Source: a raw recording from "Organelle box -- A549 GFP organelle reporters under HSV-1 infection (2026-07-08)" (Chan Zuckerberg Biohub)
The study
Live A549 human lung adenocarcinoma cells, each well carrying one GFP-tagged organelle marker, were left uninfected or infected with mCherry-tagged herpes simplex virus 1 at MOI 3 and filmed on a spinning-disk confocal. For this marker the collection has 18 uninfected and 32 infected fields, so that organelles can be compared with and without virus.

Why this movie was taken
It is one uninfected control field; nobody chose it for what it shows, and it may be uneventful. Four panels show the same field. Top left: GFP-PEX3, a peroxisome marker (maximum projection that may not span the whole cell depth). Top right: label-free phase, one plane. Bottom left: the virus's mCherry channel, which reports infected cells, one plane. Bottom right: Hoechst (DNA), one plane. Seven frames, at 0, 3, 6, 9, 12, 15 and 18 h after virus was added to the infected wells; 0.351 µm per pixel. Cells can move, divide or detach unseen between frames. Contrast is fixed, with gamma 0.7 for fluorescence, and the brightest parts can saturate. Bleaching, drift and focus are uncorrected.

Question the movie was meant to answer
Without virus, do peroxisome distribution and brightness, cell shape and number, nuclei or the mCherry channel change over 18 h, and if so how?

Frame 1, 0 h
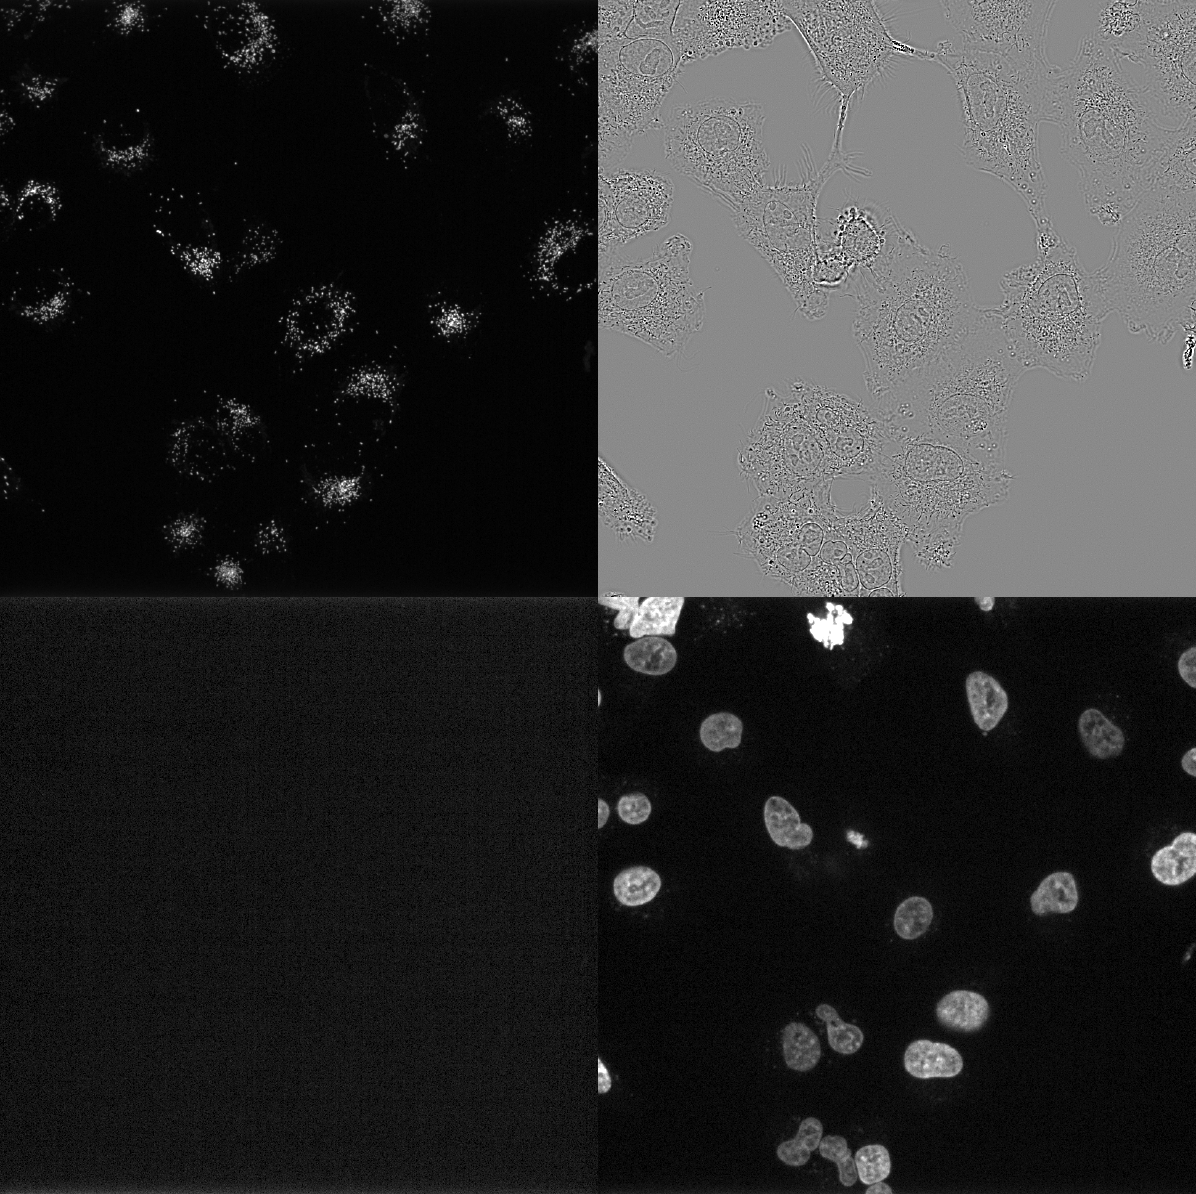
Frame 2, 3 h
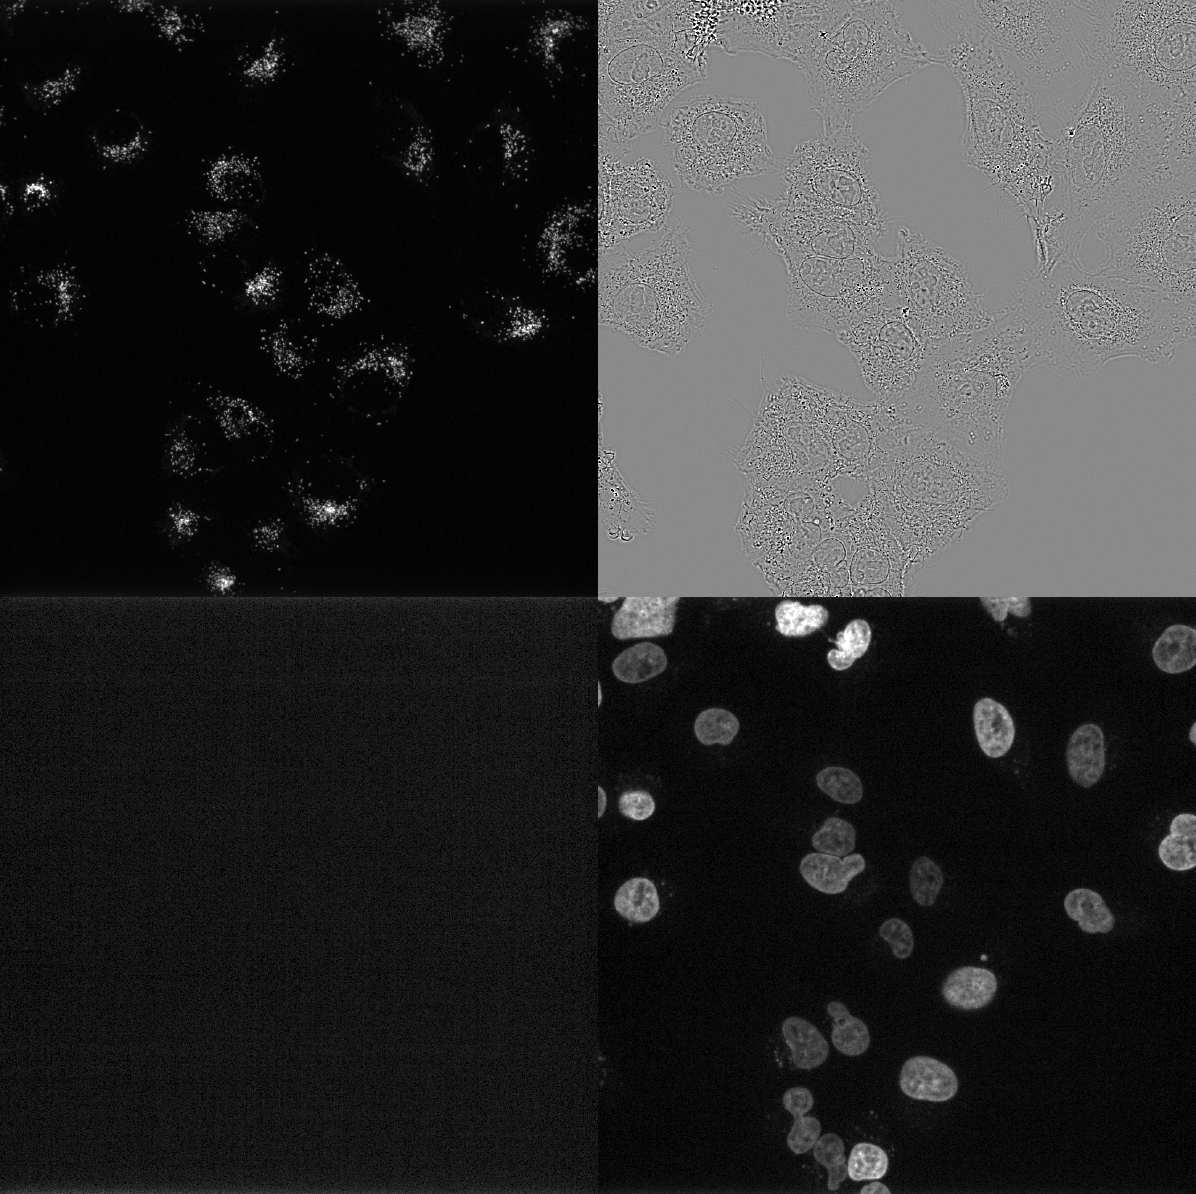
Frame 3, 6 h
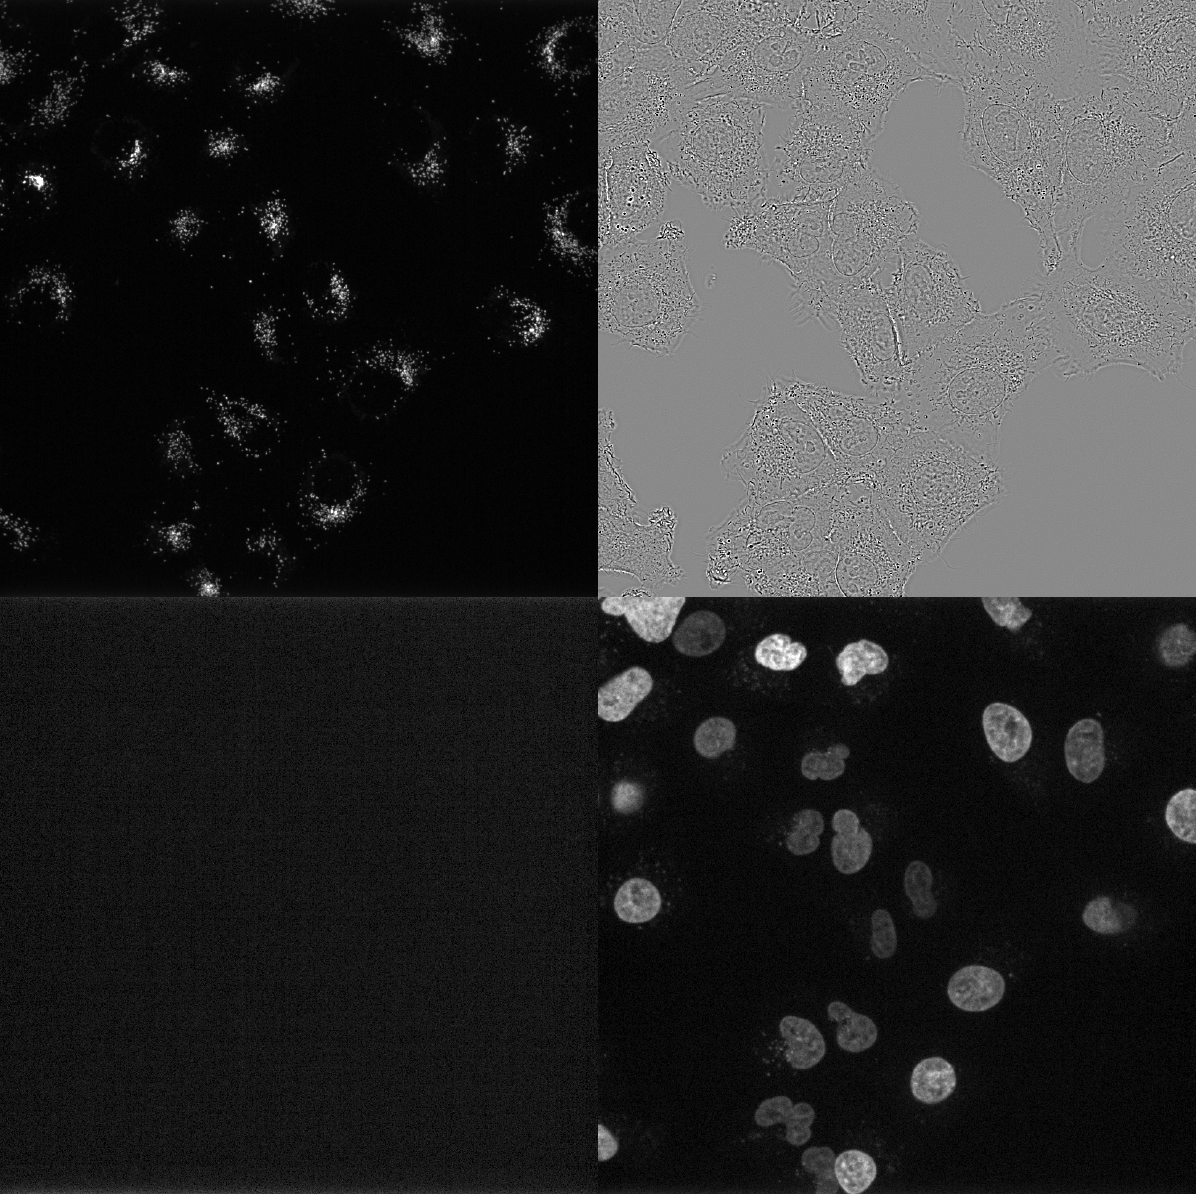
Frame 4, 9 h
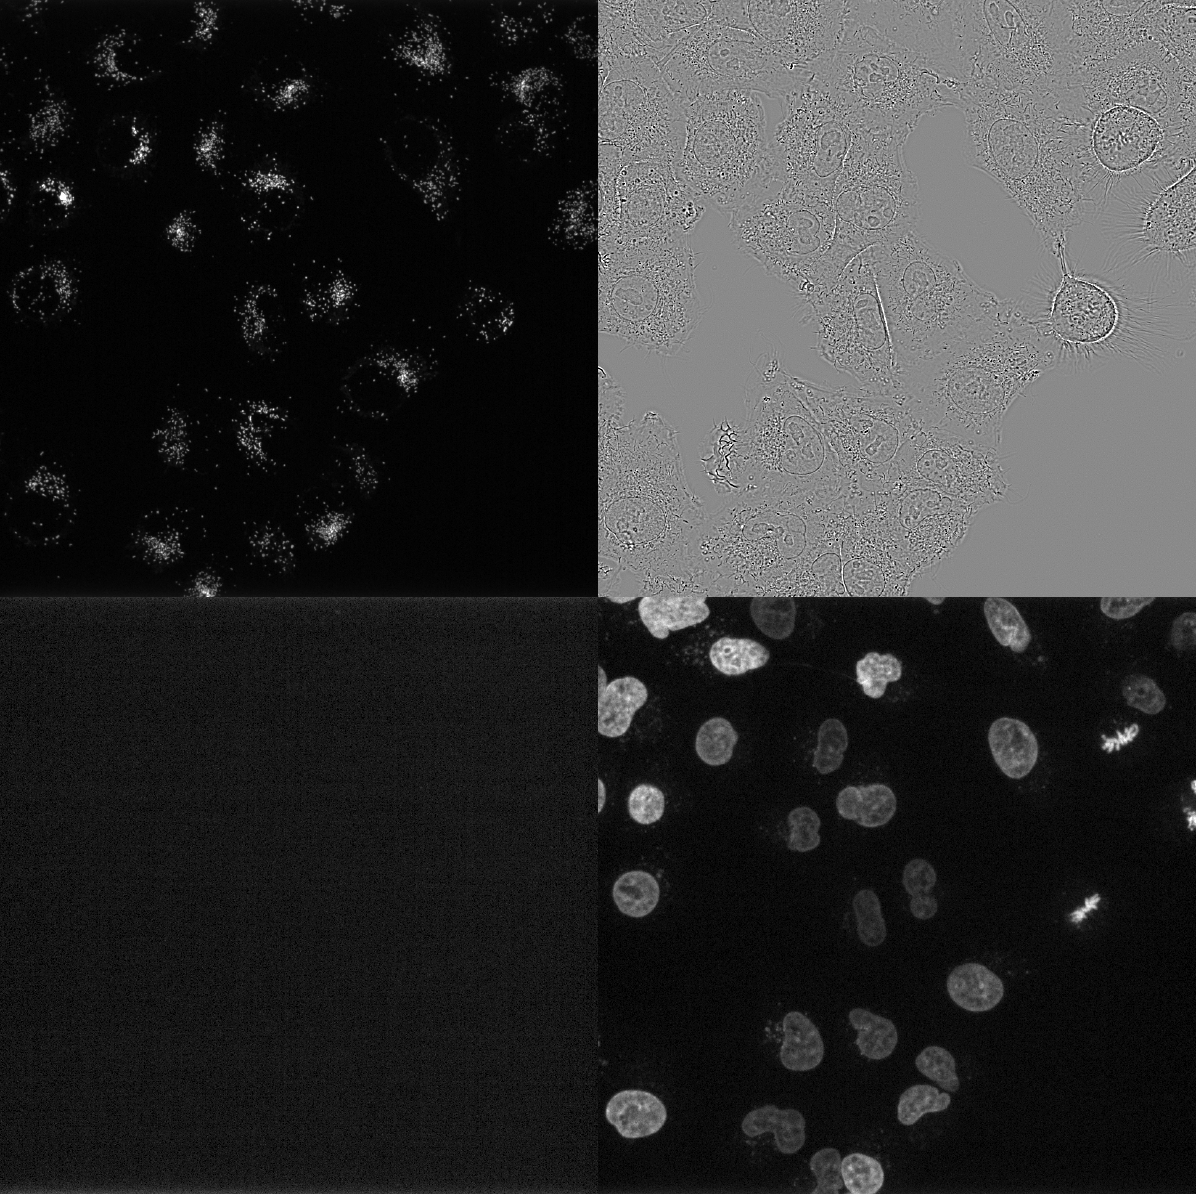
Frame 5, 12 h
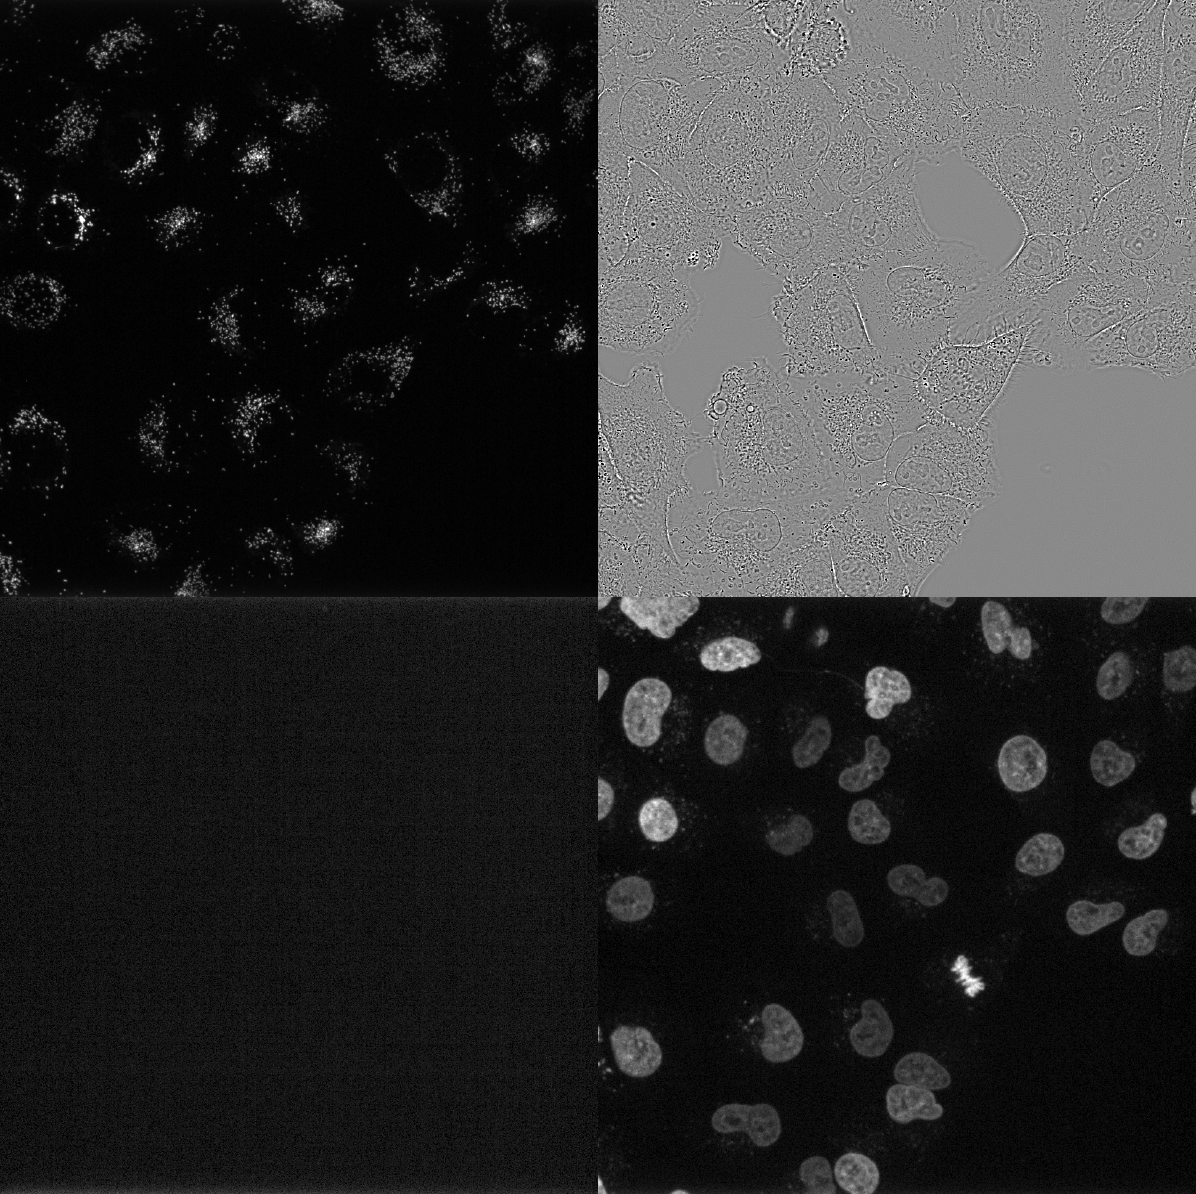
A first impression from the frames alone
Peroxisomes may open into a ring around the nucleus in the last hours before mitosis. Three cells that divide or enter mitosis by the next frame carry peroxisomes as a broad ring or arc around a large or bright nucleus, not as a compact juxtanuclear cluster: the central oval cell at 0 h (two small nuclei by 3 h), the upper-right cell at 12 h (apparently two nuclei by 15 h), and the left cell at 15 h (condensed by 18 h). A G2 redistribution as centrosomes separate and microtubules reorganise is an inference. It would differ from the mitotic scattering already noted because it appears while the nucleus is still in interphase. A round-nucleus cell at the left also has a ring at 12 h but remains single through 18 h, so a ring is not a sufficient predictor and large, flat cells may simply show rings more often.

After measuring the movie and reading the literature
No peroxisome ring before division, perhaps slight loosening
In uninfected lung cancer cells a ring of peroxisomes around the nucleus did not foretell division (8 of 35 cells about to divide had one, about 5 expected), though in 25 of the 35 the peroxisomes were somewhat more evenly spread than in similar cells that did not divide.

The test the claim most needs came out against it. Rings were no more frequent before division than in size-matched cells that did not divide: 8 of 35 against 5.4±2.0 expected, and 8 of 123 ring measurements preceded division against 27 of 612 others (p=0.35). Shuffled eye scoring agreed, 6/35 versus 4/35. Tests of cause, whole-cell size and finer timing cannot be run on these data.

The first reader's three cells do divide or are in mitosis by the next frame, but only the central one is a ring; the others are arcs that opened over several frames. The same field has cells that keep a one-sided cap until mitosis, and only 1 of 10 pre-division cells there is a ring. A non-dividing cell opens just as far, and one in another field, linked by eye, stays ringed for 18 h.

A weaker statement survives with reservations. Peroxisomes were more evenly spread around the nucleus in 25 of 35 pre-division cells than in matched non-dividers (binomial p=0.017). Their spread was larger in 22 of 35 (p=0.175) and one-sidedness lower in only 17 of 35. Compared with their own previous frame, 21 of 29 became more even against 185 of 359 others (p=0.034), but after matching nuclear growth this fell to 15 of 28 (p=0.17), while spread still rose in 19 of 28 (p=0.024). Two of three other movies show little, and leaving out the third gives p=0.08. Growing or flatter cells are therefore a serious rival.

The green image is a maximum projection, so peroxisomes above or below a nucleus can mimic a ring. Pre-division cells carried more signal over the nucleus than controls in only 10 of 35, so this does not explain the whole, but in the field with most rings they did carry more. Three-hour gaps also blur timing: the two timing groups do not differ. The count covers 35 cells in four uninfected fields from two wells, and nothing is claimed about other cells, markers or infection.

The record has no paper. The nearest work I opened, a review, places peroxisome redistribution in prophase (PMC6664238); PMC2633614 shows spindle-pole clusters in mitosis. What could be new is only a small loosening before visible chromatin condensation, about one chance in four.

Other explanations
1. Memorable examples: explains the strong ring wording (about 80% for that wording). 1/10 rings among the field's pre-division cells; without the three named cells the remaining seven give H 5/7, rg 6/7, Rv 4/7.
2. Growing, large or flat cells spread peroxisomes whether or not they divide (about 40% as the full account of the loosening). For: larger pre-division nuclei (median 2233 versus 1778 px); the non-divider opens while growing; growth matching removes the H change (15/28). Against: nuclear area does not correlate with Rv in controls (rho -0.05); rg still rises after growth matching (19/28, p=0.024). Whole-cell area and flatness could not be measured from the phase plane.
3. Ring cells as a stable type: a cell in D_4_3, linked by eye across a 60 px move, is ringed at all 7 frames (Rv 0.07-0.35) and does not divide. Exists; does not explain loosening.
4. Chance and flexible measurement (about 10% alone): several metrics tried; cells share fields.
5. Projection: signal over the nucleus goes with low Rv (rho -0.38), but pre-division cells have more than controls in only 10/35, opposite to what this needs. In other4 it is higher (+0.087), so there, where 5 of 8 rings lie, projection may contribute.
6. Prophase already begun: scored nuclei look interphase in Hoechst, but early prophase is not excluded.

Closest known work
Nearest opened: PMC6664238 (review, peroxisome passages). Its caption says endosomes, mitochondria and peroxisomes are separated and evenly redistributed in prophase; its text says peroxisomes cluster at spindle poles. Same: a peroxisome rearrangement around mitotic entry. Different: prophase, not the interphase frame before, and no measurement in the passages read. Left as new: only a possible small, earlier loosening in A549.
PMC2633614 (opened): peroxisomes even in interphase HEK293, at spindle poles from metaphase; HeLa at poles throughout division, NIH3T3 late. Mitosis itself, no last-interphase measurement in the passages read.
PMC2850381 (opened): G2 recruitment of BICD2/dynein to nuclear pores; possible mechanism, not peroxisomes.
PMC5888202 (opened): peroxisome motility via MIRO1; no G2 data in the passages read.
PMC10941482 (not opened, search abstract): Golgi unlinking in G2, a parallel.
PMC10874541 (not opened): U2OS peroxisome screen with Hoechst cell-cycle analysis; might hold relevant data. PMC5333555 unavailable.

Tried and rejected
Went against the reading: ring enrichment by Fisher test at four cut-offs (all p>0.09); eye scoring (p=0.23-0.73; imperfectly blind, I recognised some main-movie cells); Rv by count 17/35, rg by count 22/35, H change after growth matching 15/28, Rv change 15/28, rg in other2 -0.07; H without other4 p=0.08; new rings 1/23 versus 29/355 and broad arcs 4/21 versus 49/299; centroid offset not different, p=0.37; late timing not separable.
Earlier tests more favourable but with repeated controls: H p=0.001, rg p=0.004, Rv p=0.027; spot rg p<0.0005, H p=0.001 with crowding matched. A check removes 85 control measurements that were earlier frames of known dividers and uses one value per track (233 tracks).
PEX3 brightness: higher in pre-division cells than area-matched ones (p=0.038), hence matched; own change not significant (p=0.10).
One event on a wrong nucleus dropped; 8 of 36 were uncertain; dropping a weak call in other4 leaves H 25/34. Scripts failing part-way: checks (rerun in 26), and the last lines of 30 (rerun in 34).
Not possible: whole-cell area, centrosome or cell-cycle state, finer timing.

